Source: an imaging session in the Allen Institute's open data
# A glance changes layer 4 more than the cells beneath it in one mouse's visual cortex

A mouse with its head fixed, sitting still before a screen, seems to receive the same input each time a film is replayed. This mouse did not. On average about every ten seconds, its eye jumped sideways by some ten degrees and lingered there. For the small neurons of layer 4, the main destination of the picture sent by the thalamus, a shift of that size roughly halved the resemblance between responses to two showings of the film. Large neurons just beneath them, probably at the top of layer 5, lost only about a fifth.

This recording appears to straddle the border between those two layers, and so shows two stages of the cortical circuit at the same moment. They also differ under a flashing screen, which drives many of the large cells for minutes on end. Both stages change with the animal's state. In the calm mouse the tissue pulses as a whole with each flash, while in the aroused mouse it pulses less and says more about the picture.

## The circuit and the experiment

In the textbook account of primary visual cortex, layer 4 cells combine thalamic inputs into small receptive fields, the patches of the visual scene to which they respond. Layer 5 pyramidal cells gather input from the layers above, and some directly from the thalamus, and send the result to other cortical areas and to structures below the cortex.

Here, excitatory neurons of a five-month-old male mouse carried the calcium indicator GCaMP6s. They were imaged for an hour, six times a second, in six planes from 338 to 418 µm deep. Many appeared in several planes, and the 2,217 outlines reduce to about 1,139 neurons. Of these, 1,074 had small cell bodies and are called layer 4 cells below. The other 65 were 1.7 times larger in cross-section, lay in the deepest planes and mostly at one side of the field, and are called layer 5 cells. These names rest on size and depth alone.

"Activity" means the percentage rise of a cell's fluorescence above its quiet level, after removing the glow of the neuropil, the surrounding mesh of axons and dendrites. It includes a floor of noise, so differences mean more than absolute levels. The neuropil itself serves as a measure of the pooled local signal.

The mouse had no task. It saw drifting gratings, either full-screen or in a patch, a two-minute film, five minutes of plain grey, and four blocks of flashing at 3.2 frames a second. Two of those blocks showed scattered black and white squares and two showed photographs. The film drove 57% of cells repeatably, 19% were tuned to full-screen gratings and 16% to the patch. The mouse was calm (still, with a small pupil) for 64% of the time and aroused (wide pupil, usually running) for 18%.

## Gaze shapes which layer 4 cells respond

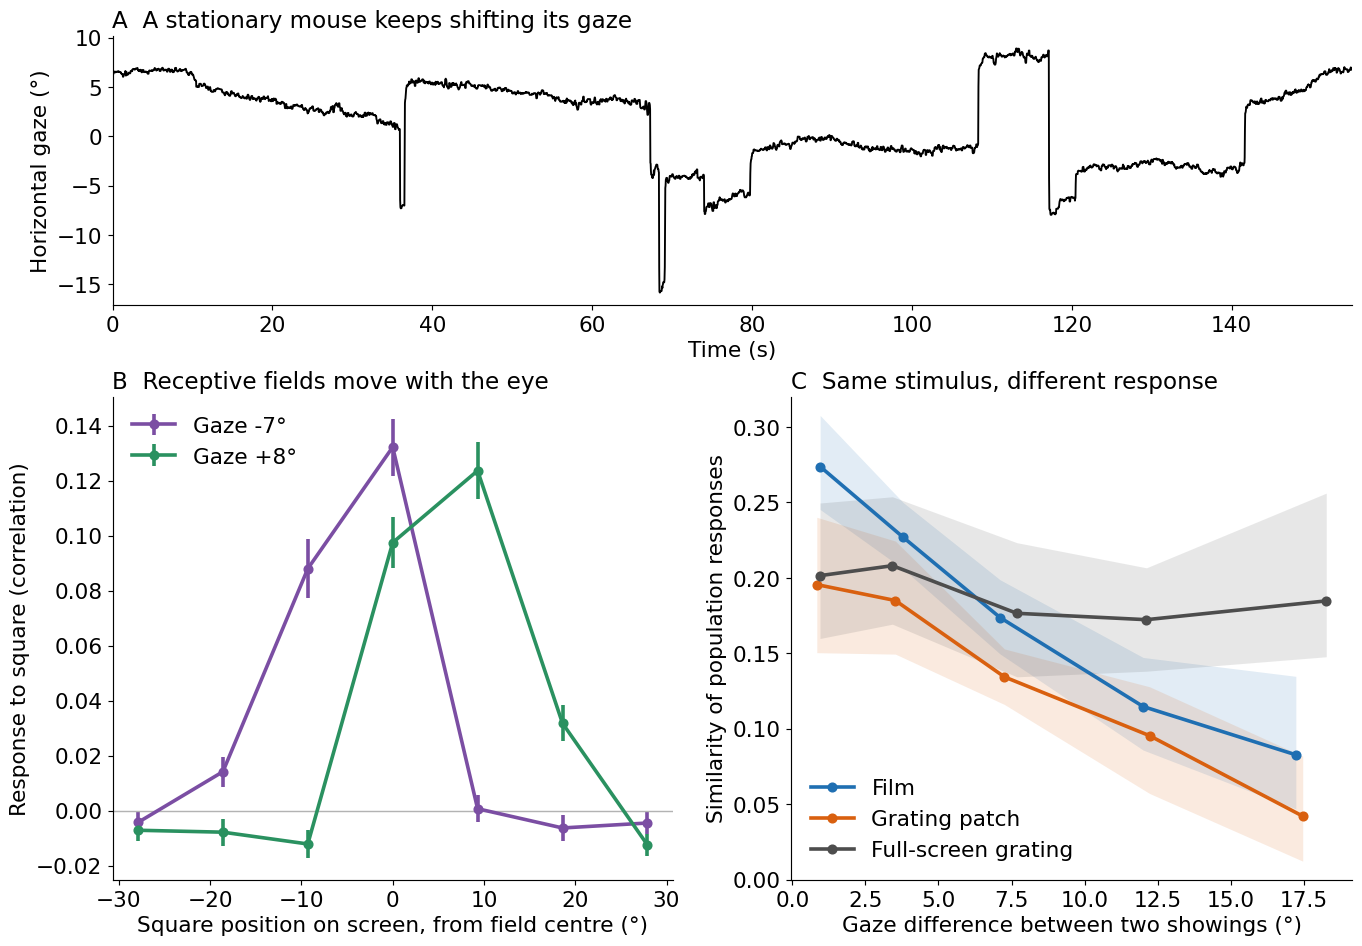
Even when stationary, the mouse made 5.5 saccades, or rapid eye jumps, per minute. They were nearly all horizontal, with a median size of about 10°, and gaze ranged over about 20° (panel A). Around running bouts the rate rose to 21 per minute. Head-fixed mice are known to make saccades together with attempted head turns (Zahler and colleagues, 2021), so these are probably remnants of attempts to look around.

Receptive fields travelled across the screen with the eye (panel B). That shift, with the squares taken to be about 9° wide, provides an approximate scale for the angles given here, and the two blocks of squares independently gave the same scale. With the squares placed relative to the eye, 236 cells had a detectable field, compared with 142 relative to the screen and 122 with a mistimed eye record.

The consequence for the film was large (panel C). Take two showings of the same second of film, both with the mouse stationary, and correlate the pattern of activity across the 654 film-driven cells. The similarity was 0.27 when gaze matched within 2°, and 0.11 when it differed by more than 10°. Unrelated moments scored about zero. Elapsed time mattered far less: with gaze matched, showings about 3 minutes apart scored 0.29 and those about 26 minutes apart 0.26. Among these stationary showings, pupil size explained little more.

The gratings point to the cause. A grating that fills the screen offers a cell much the same stimulus wherever the eye points, and its similarity barely changed with gaze, from 0.20 to 0.18. A grating in a patch slides on and off receptive fields, and its similarity fell from 0.20 to 0.08. Brain movement, or a general eye-position signal, should have disturbed both alike. The cells are most probably reporting faithfully on a displaced retinal image.

The screen also moved the eye. Full-screen gratings dragged it along by about 0.9° in two seconds, in the direction of drift on 92% of saccade-free trials, whereas the patch moved it less than 0.1°. This is the optokinetic reflex, which steadies the retinal image. During the film, vertical gaze followed a similar path on each showing (correlation 0.47). Some of what repeats in a response to film may therefore come from repeated eye movements.

Changes in behaviour are known to be able to pass for drift in the visual code (Sadeh and Clopath, 2022). In this mouse, a gaze shift the size of one ordinary saccade altered the population response more than the passage of twenty minutes did.

## The large cells below hold their response

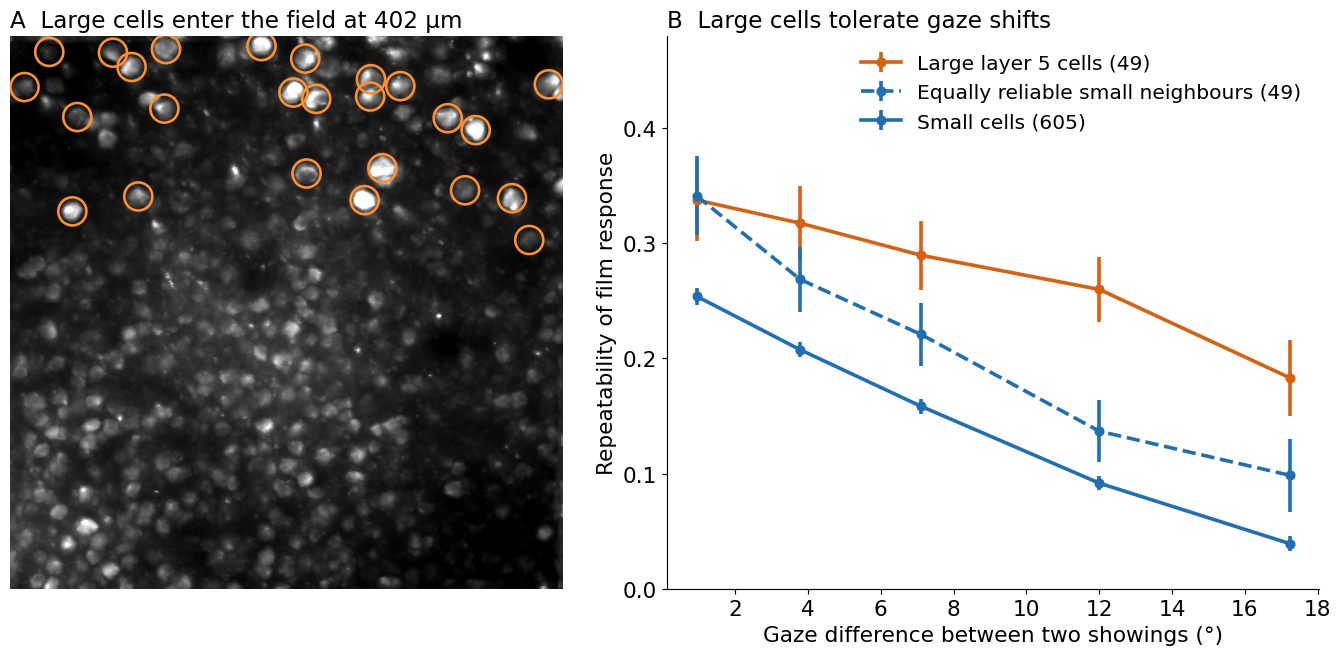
The 605 film-driven layer 4 cells had an average repeatability, the correlation of a cell's response between showings, of 0.25 with matched gaze. With gaze more than 10° apart, 13° on average, it was 0.08, so they kept 32% (95% interval across cells, 28–36%). The 49 film-driven layer 5 cells went from 0.34 to 0.25 and kept 73% (62–86%).

Large cells give cleaner signals, and these sat in one part of the visual map (panel A). That explains only part of the difference. Small cells chosen to be nearby and equally repeatable kept 39% (panel B), or 49% when chosen on separate showings. Small cells in the two deepest planes were intermediate, at 54%. The 31 of them on the same side as the large cells kept about 70%, against 25% for cells in the upper planes on that side. Tolerance thus went with depth more than with size, as expected if these deep small cells already belong to layer 5.

The contrast survived removal of slow swings in activity. It was weaker for firing inferred from the calcium signal, about 50% against 20%, and on that noisier measure the comparison with matched neighbours was not significant.

The obvious mechanism is pooling. A cell that sums inputs with slightly different field positions will respond to a feature even after it has shifted. Yet the layer 5 fields mapped with squares were hardly wider than those of layer 4, although the squares are a coarse probe. One guess is that the large cells pool over the fine arrangement of light and dark within a region. Another is that they follow broad properties of the scene, such as overall motion, which a glance leaves unchanged. Either way, the deeper cells carried a description of the film that depended less on where the eye pointed.

## Flashing drives nearly a third of the layer 5 cells

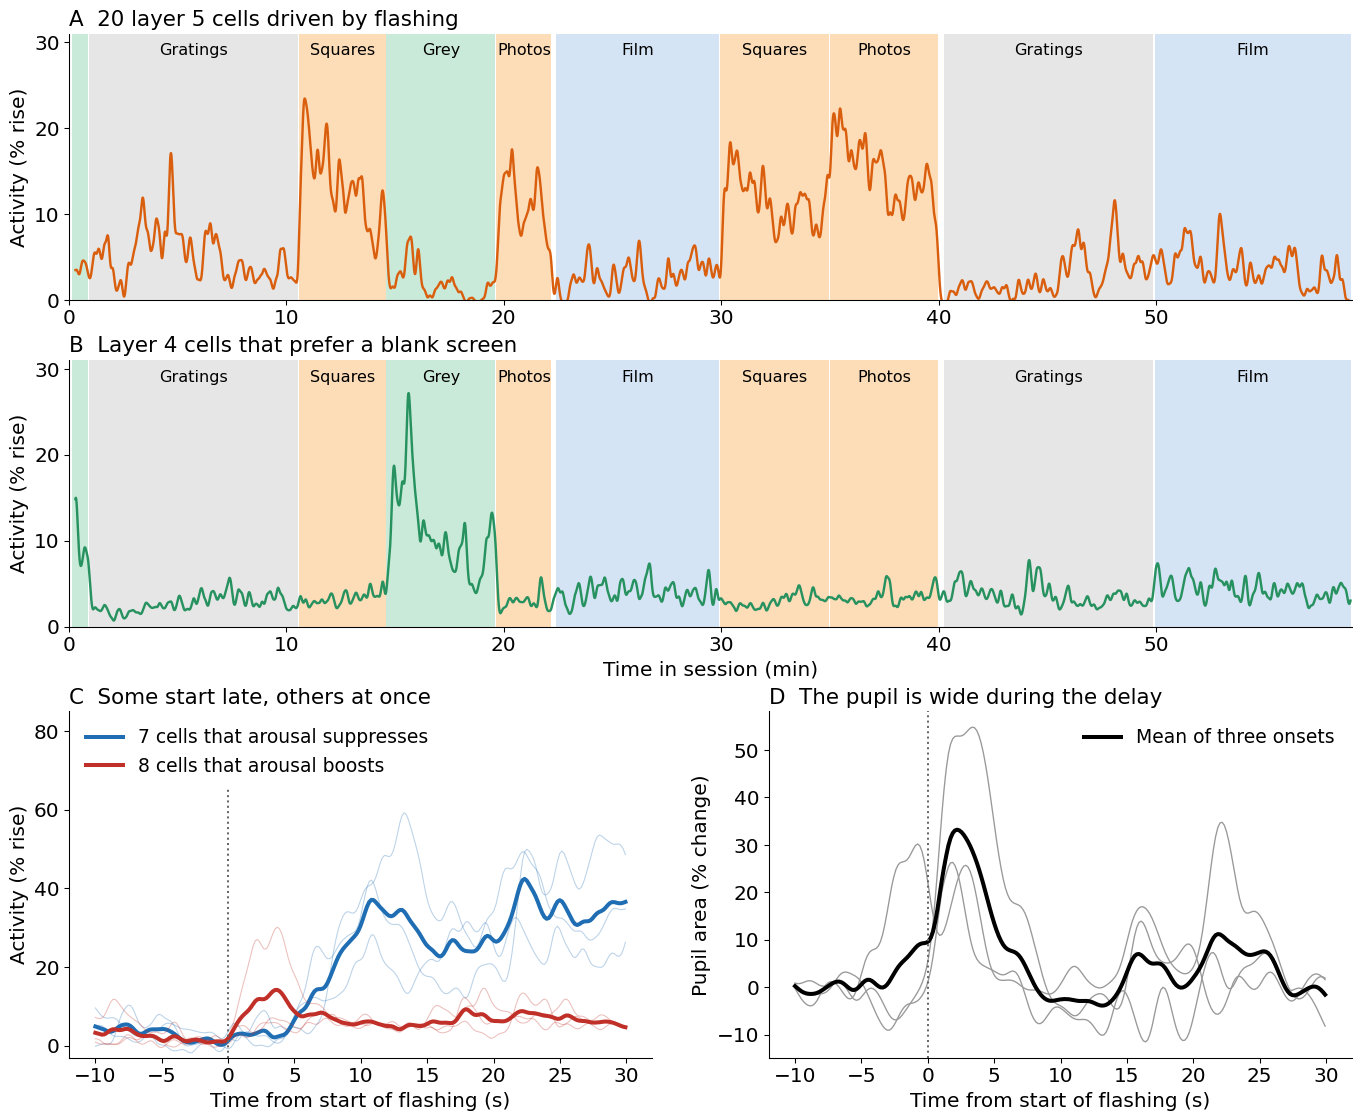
Scattered squares are a weak stimulus for most of layer 4, whose mean activity was 3.5% during squares and 3.8% on grey. But 20 of the 65 large cells (31%) stayed at least three percentage points above their grey level in both blocks of squares. Only 4% of small cells did so, or about 8% of those with comparably strong signals. Another 11 large cells, and a tenth of the small ones, fell by as much.

In the calm mouse the 20 cells averaged 2.3% on grey, 4.0% during the film, 6.0% during full-screen gratings and 13.2% during squares (panel A). The photographs played no part in choosing them and look nothing like the squares, yet drove them to 14.4%. What the two stimuli share is abrupt change three times a second. The cells were not blind to position, since most had a mappable receptive field. Over four or five minutes of flashing their activity faded by a quarter to a half.

Arousal divided this group. Seven cells fell with arousal in all four flashing blocks, from 25% activity to 3% on average, while eight rose in all four, from 6% to 15%. The two sets also differed in timing (panel C). At the three onsets that did not follow other flashing, the cells that arousal boosts got halfway to their sustained level within about two seconds. The cells that arousal suppresses stayed nearly silent for about five seconds and took 6 to 9 seconds to get halfway. Six of the seven showed this delay individually. The indicator alone is unlikely to explain it, because brief calcium signals in the same cells halved within about two seconds.

The delay may partly reflect a passing alertness. Each of the three onsets came within a few seconds of a saccade, with the pupil enlarged by 26–55% (panel D), and the late cells climbed as it narrowed again. Spontaneous dilations later in the blocks lowered their activity by only about a sixth, however. A true build-up, from facilitating synapses or tiring inhibition, may therefore contribute as well. Three onsets cannot separate these possibilities.

Across the population, evidence for a memory of the preceding stimulus was weak. Responses to a full-screen grating differed by about 10% or less according to whether the preceding one had a similar or a roughly perpendicular direction. Responses to a photograph were more alike when the same picture had preceded it, but lingering calcium could account for that.

## A blank screen has its own cells

Layer 4 was about as active with nothing to see as with a film. Mean activity in the calm mouse was 3.8% on grey, 4.0% during the film and only 2.9% in blocks of full-screen gratings. Stimuli mainly changed which cells were active.

About 60 small cells, or 5–6%, stood out in the first two minutes of grey (panel B above). In the remaining minutes they averaged nearly 10% while the mouse was calm, three times the level of other small cells, whereas in every stimulus block they averaged only 2–5%. They had also been active, at 9%, before the first stimulus of the session. When a grating was occasionally left out, they rose by three percentage points within three seconds. The one bout of running in the long grey period brought them down to about 5%.

Cells suppressed by contrast have long been known in the visual pathway, and in mouse cortex many are inhibitory neurons of the VIP class (Millman and colleagues, 2020). The cells here belong to an excitatory line. They may inherit the property from the thalamus, or be excitable cells that any patterned scene holds down through local inhibition. Two thirds still followed the film repeatably.

Activity on grey bore a trace of visual organisation. Once the swings shared by all cells were set aside, pairs with similar film responses were slightly more likely to fluctuate together. The correlation between the two measures was 0.05, against less than 0.005 for shuffled records, and distance between cells did not explain it. Five minutes gives a very noisy estimate: the pairings in the first half of the grey period matched those in the second at only 0.08. The true overlap with the film is therefore probably larger, by an unknown amount.

## Calm cortex pulses together; aroused cortex tells pictures apart

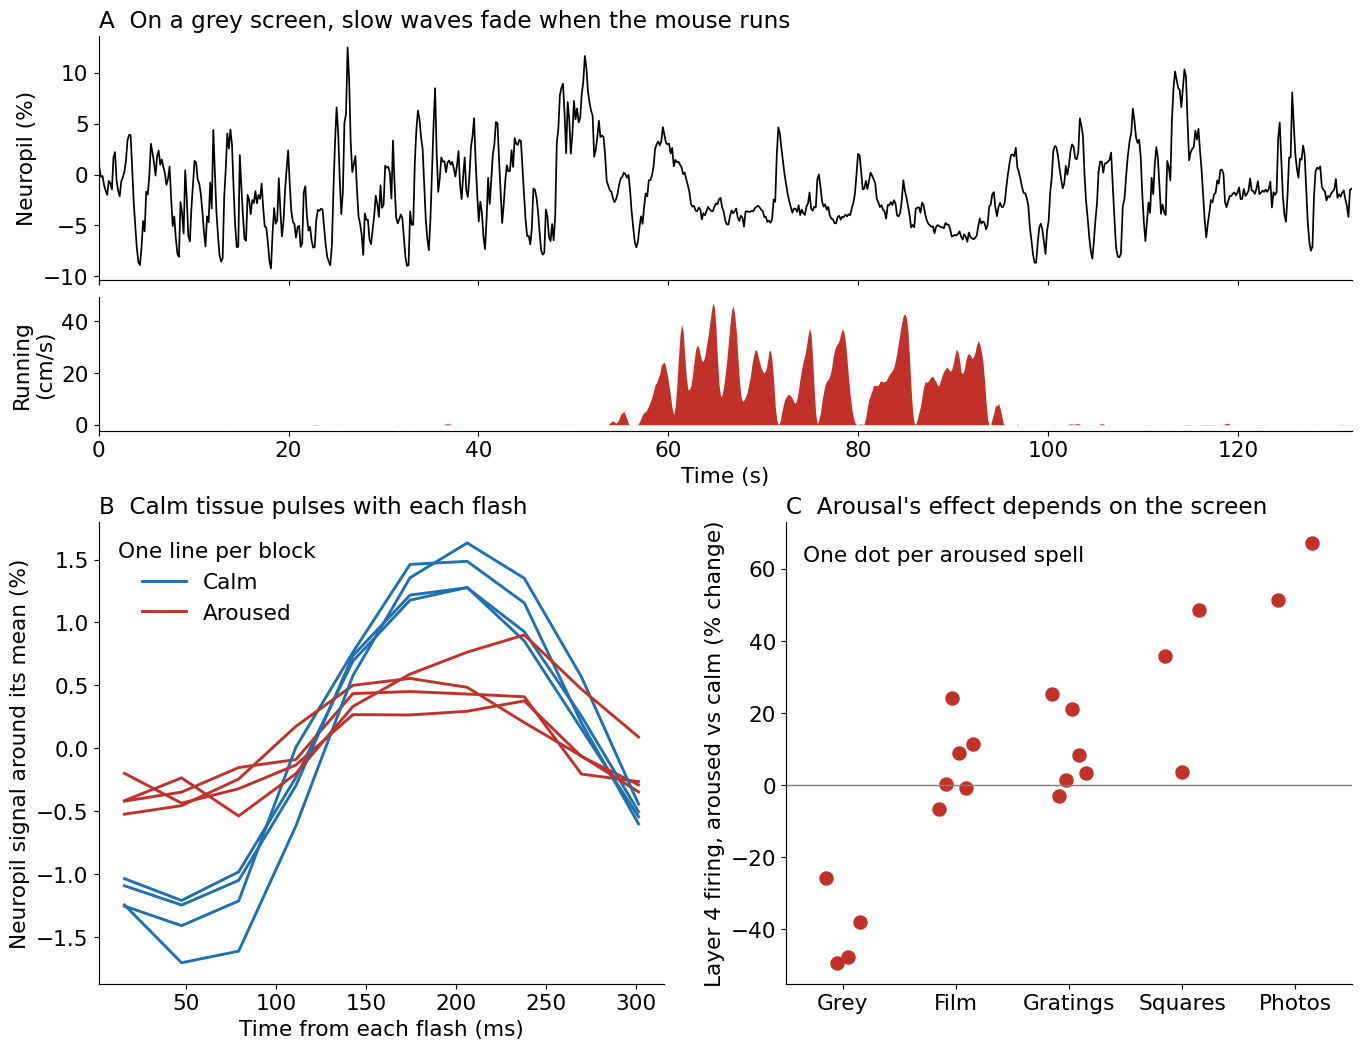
On grey, large slow waves rose and fell in the neuropil about 17 times a minute. During the bout of running, the slow fluctuation shrank by about 60% (panel A). This resembles the familiar change from synchronised to desynchronised cortex.

Under flashing, the calm tissue locked to the screen (panel B). The neuropil began to brighten about 100 ms after each new frame and peaked near 200 ms, swinging by 2.6–3.5% from trough to peak. Sparse squares produced almost as large a pulse as whole photographs. With arousal the pulse became 2.3 to 3.9 times smaller, in all four blocks, although the average glow rose. Running was not required: in the stationary mouse the pulse halved between the smallest and the widest pupils. Stray light from the screen would have neither this delay nor this dependence on state.

As the shared pulse shrank, the cells became more informative. A fixed sequence of twelve photographs was shown 40 times, and the mouse was aroused for the last nine. In those nine, the cells' fast responses identified the photograph on 69% of presentations. Equally long earlier stretches gave 40% on average and never more than 49%, with chance at 8%. The gain barely showed in the slow calcium level, which smears successive pictures together.

That was a single spell of arousal, but the film agrees. For the same moments of film and similar gaze, two aroused showings had a similarity of 0.35 and two calm ones 0.22. A calm and an aroused showing matched least, at 0.17, so arousal changed the pattern as well as steadying it. Better decoding during running is known from larger surveys (Christensen and Pillow, 2022).

The visual cortex of immobile mice has a 3–6 Hz rhythm that is strongest in layer 4 and is interrupted by movement or by a visual stimulus (Senzai and colleagues, 2019). The flashes fell within that range. One guess is that repeated flashes drive a resonance of the resting thalamus and cortex, in which almost any change triggers a large collective response that says little about its cause. With only one flash rate, this session cannot separate resonance from a response that is simply briefer and more synchronous at rest.

## Arousal can raise or lower activity, depending on the screen

Arousal did not act as a single volume control (panel C). Inferred firing in layer 4 fell by 26–49% in four aroused spells on grey. It changed little during the film and gratings, rising by 6% and 9% on average. It rose by anything from 4% to about 50% during squares, and by 51% and 67% in the two spells during photographs. Three of the grey spells came just after a stimulus, which may have deepened the fall; the one within the long grey period gave the 26%. Inferred firing retains some neuropil signal, but activity with the neuropil removed also fell on grey, by 25–40%, and rose during photographs, by 34–43%.

Twice the mouse stayed aroused as the photographs ended, and firing swung from well above the calm level to about half of it. Brain movement or blood flow would not be expected to reverse sign with the screen. A likely explanation is that arousal removes internally generated waves while strengthening responses to rapidly changing input. On grey only the loss is visible.

The layer 5 cells responded to arousal individually. Each cell's change was much the same across the four flashing blocks, with correlations of 0.74–0.86 between blocks, compared with 0.14–0.33 for the noisier small cells. The eight flash-driven cells that rose with arousal did not do so on grey, which argues against their simply moving into focus. Together with the seven that fell almost silent, they suggest that rest and arousal route the same stimulus through partly different output neurons. Whether those neurons project to different targets is unknown.

## How far this reaches

All of this comes from one hour in one mouse, with 65 large cells and few spells of arousal, in which running and a wide pupil mostly came together. The dependence on gaze is the firmest result, because it appears in receptive fields, film and grating patches and nearly vanishes for full-screen gratings. The gaze tolerance of the layer 5 cells and their liking for flashes need other animals, and the late start rests on six cells and three onsets. The proposed mechanisms are inferences, since nothing in the circuit was manipulated.

